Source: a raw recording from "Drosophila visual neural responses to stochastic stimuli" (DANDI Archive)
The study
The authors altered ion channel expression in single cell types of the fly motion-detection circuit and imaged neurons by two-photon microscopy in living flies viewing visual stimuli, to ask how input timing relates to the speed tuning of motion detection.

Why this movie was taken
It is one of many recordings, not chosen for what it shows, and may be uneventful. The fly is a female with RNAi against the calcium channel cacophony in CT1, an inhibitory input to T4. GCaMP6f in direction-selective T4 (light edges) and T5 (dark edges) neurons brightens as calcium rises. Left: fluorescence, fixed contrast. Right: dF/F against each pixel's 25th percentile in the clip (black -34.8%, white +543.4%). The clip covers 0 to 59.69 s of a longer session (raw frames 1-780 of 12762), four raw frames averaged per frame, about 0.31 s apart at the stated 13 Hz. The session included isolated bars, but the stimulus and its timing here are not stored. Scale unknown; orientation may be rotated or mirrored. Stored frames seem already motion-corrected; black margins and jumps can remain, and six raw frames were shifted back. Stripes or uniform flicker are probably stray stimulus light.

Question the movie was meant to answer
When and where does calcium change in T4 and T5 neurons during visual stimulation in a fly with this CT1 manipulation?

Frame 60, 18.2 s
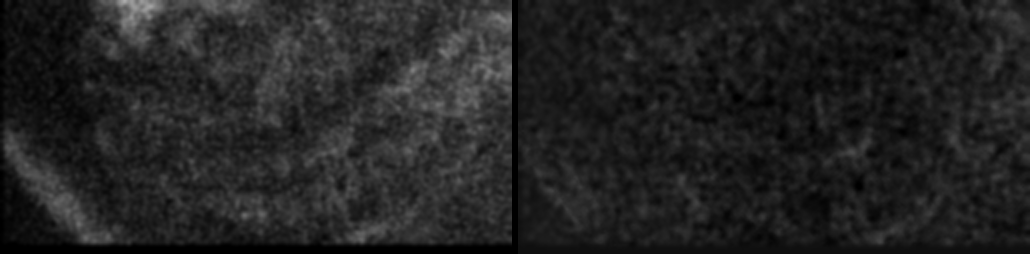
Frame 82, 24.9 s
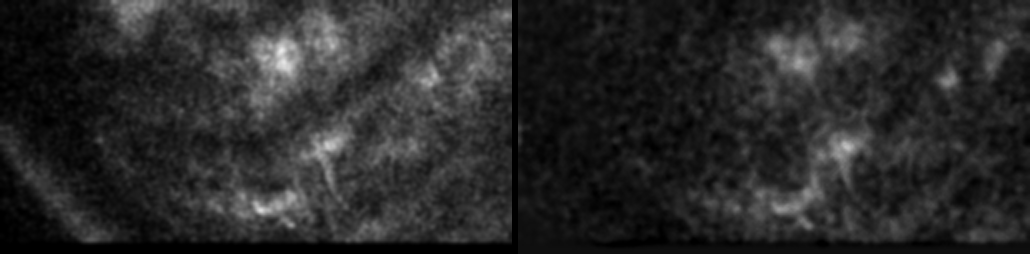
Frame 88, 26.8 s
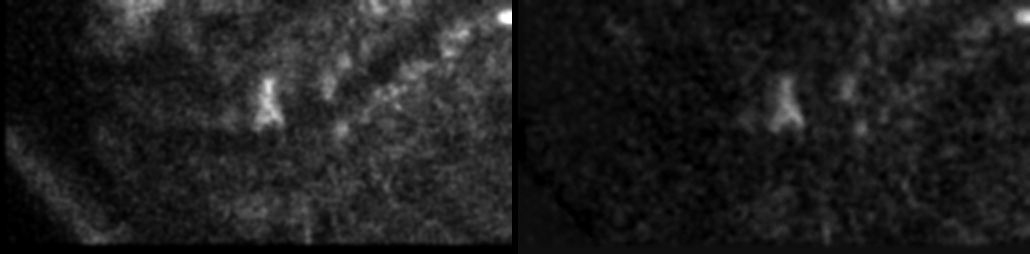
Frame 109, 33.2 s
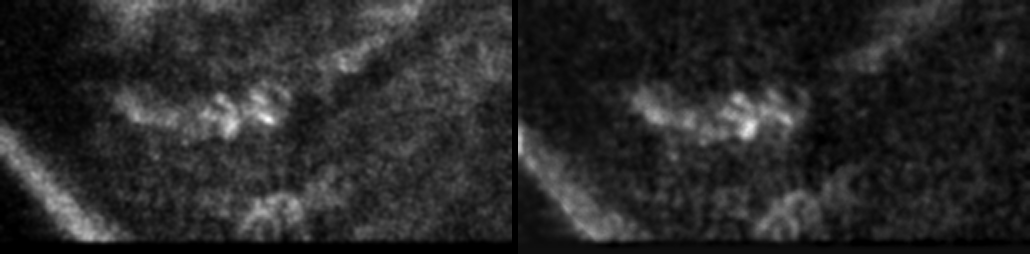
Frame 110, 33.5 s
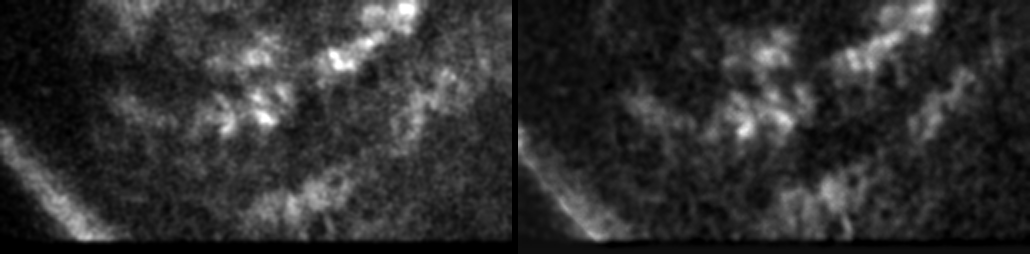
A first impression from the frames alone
One seam-side site becomes active just after successive sweeps end. Frames show a compact patch at nearly the same place beside the seam at 27.1 s, 37.2-39.1 s and 51.1-52.6 s, with a slightly lower neighbour at 15.1-16.9 s. By the notes' times, each onset (about 14.2, 27.1, 36.9 and 49.8 s) falls within roughly a second of the main terminal sweep ending. This happens after both brightening and darkening, and the last two episodes last for seconds. The notes called each one spontaneous or local and did not link them. T4/T5 terminals should fall silent once their motion ends, so a repeated late response at one site suggests something else. It could be a column viewing the end of each path, a response to motion stopping, release from inhibition, or a cell tuned to what the display does next. The 15.1 s episode overlaps a tissue displacement and may be a different neighbour, so the strongest evidence is the last three episodes. One fly cannot link this to the CT1 knockdown.

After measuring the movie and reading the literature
Neighbouring motion-cell endings fire near sweep ends
In one fly, a tiny spot among motion-detecting nerve endings lit up within about a second of the end of three of four slow changes in screen brightness, but it was at least two neighbouring patches, one seen after both darkenings and another after a brightening, so it is probably ordinary stimulus-related activity of different endings.

First, what could not be tested: the stimulus log is not stored, the clip is the first 60 s of a longer session, and three events at a site chosen after the fact allow no useful chance test.

T4 and T5 cells signal moving light and dark edges, and their terminals lie in layers of the lobula plate. The first reader saw one spot beside a dark seam switch on after successive sweeps. The activity is real: against its surround it rises 8-10 noise SDs at 26.8-28.3, 36.6-39.4 and 49.8-52.9 s, with only a weak tail near 40 s besides.

It is not one site. The 27 and 50 s events share a footprint (r 0.95-0.97), though their centroids differ by 3.4 displayed pixels. The 37 s event lies 7-8 pixels away (r about 0.4), while surrounding tissue shifts by 2 pixels or less. Nor is it only late: the 37 s footprint is weakly active at 34.8 s during the sweep, and the 15 s neighbour is a third footprint that fires with the 25 s sweep. At 27 s the spot is the end of a row lighting together.

Stray light gives a coarse stimulus clock: brightness ramps up, down, up and down in 6 of 6 flies, consistent with alternating edges, an inference. Events lie within about 1.2 s of 3 of 4 ramp ends; the first ramp has none. At 50 s the onset slightly precedes the fitted end, and at 27 s wider activity is still fading. Thus 'near the end' is supported, 'after motion stops' is not shown.

Footprints sort by polarity: one at 2 of 2 darkenings, another at 1 of 2 brightenings. The likeliest reading, about 62%, is adjacent terminals, perhaps T5 and T4, giving ordinary stimulus responses. Seconds-long patches also occur elsewhere here, in one other knockdown and in one control, but not in three further movies after the same brightening. Two other regions here pass the same late test.

Against that reading, neighbouring columns were crossed at about 25 and 47 s in opposite tissue directions, 2-3 s before the dark-linked footprint fired. An after-response to darkness remains possible on two events in one fly. No convincing repeat appeared in 0 of 5 other movies, although edge regions in one control were not inspected. Nothing links it to CT1.

The source paper could not be opened. The nearest opened paper, PMC13211874, already shows T4/T5 terminals responding to light steps without motion; what is left is one local, unreplicated timing.

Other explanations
1. True after-response to completed darkening (motion stop, static dark or release from inhibition) in one terminal group: about 15%. For: 2 of 2 darkening ends, footprint r 0.96, opposite sweep directions. Against: 2 events, centroids 3.4 px apart, onset at 50 s not after the fitted end, a row and not just the site is lit, 0 of 5 convincing repeats.
2. Unlinked activity of several terminals coinciding with ramp ends, in a site picked after the fact: about 17%. For: only 3 events; no event after the first ramp; two other regions pass the same late test here; sustained patches between sweeps elsewhere. Against: 0 sustained sites anywhere at 2-7 s in any of 6 movies, and onsets within about 1.2 s of 3 ramp ends. No chance test was possible.
3. One 'end of sweep' cell for both polarities, as first proposed: about 3%. Against: the 37.5 s footprint differs (r 0.37-0.43).
4. Motion, focus, stray light or processing artefact: about 3%. Against: annulus-subtracted, registered, local; residual shift 2 px or less; stray light is diffuse and opposite in sign for the two polarities. The 15 s episode does overlap 5-6 px shifts (frames 43-50).

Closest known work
Nearest: PMC13211874 (opened at passages). T4/T5 axon terminals imaged with calcium; T4 respond to onset and T5 to offset of full-field flashes without motion; blocking C2/C3 enhances some of these; recordings begin with ON and OFF edges in four directions. Same: terminals respond to brightness change without motion, split by polarity. Differs: 5 s flashes, other inhibitory cells, averaged cells. Left as new: at most a same-footprint event at the end of 2 of 2 dark ramps in one fly, lasting 1.5-3 s.
PMC6917495 (opened at passages): T5 whole-cell responses to static bar flashes, plateau-like on the leading side. Same: T5 signals without motion. Differs: voltage at somata, sub-second flashes.
PMC5047565 (opened at passages): T4/T5 terminals form a topographic map, bars stop and stay still for 20 s; passages read do not report single late terminals.
PMC8371135 (opened at passages): CT1, Tm9 and Tm2 carry ON information to T5; no late terminal in passages read.
PMC5582866: search abstract only.

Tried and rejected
Global intensity to define sweeps: too broad, because stray light raises the baseline. Activity area: ends 27.4, 36.6-36.9 and 48.3-48.9 s; by this measure the 27.1 s event begins before wider activity is over, against a strictly 'after' reading. Replaced by stray-light ramp fits, which are coarse (8-bit, some neural bleed, per-fly spread to 1.3 s). First kymograph script failed, fixed in a check. The global-trace correlation across flies (mean r 0.72, shuffled maximum 0.38) includes stray light and is not evidence of neural timing alone. The late test also flags (268,83) and (368,112) here, so this is 1 of 3 such regions in the movie. Positive controls: the same measures find the sweeps and the (230,118) patch. Frames of rec_15983122 and rec_15982695 viewed: in the first, late activity lies in other places and partly continues from the sweep; the second shows no clear counterpart.
Could processing have produced it? Four-frame averaging (0.31 s) blurs onset order, 1 px smoothing merges close terminals, and one plane cannot separate cells in depth; these could make several terminals look like one site, but not create three local 8-10 SD events. The 60 s excerpt limits it to one pass of four ramps. The 25th-percentile baseline was not used for the site-minus-annulus trace.

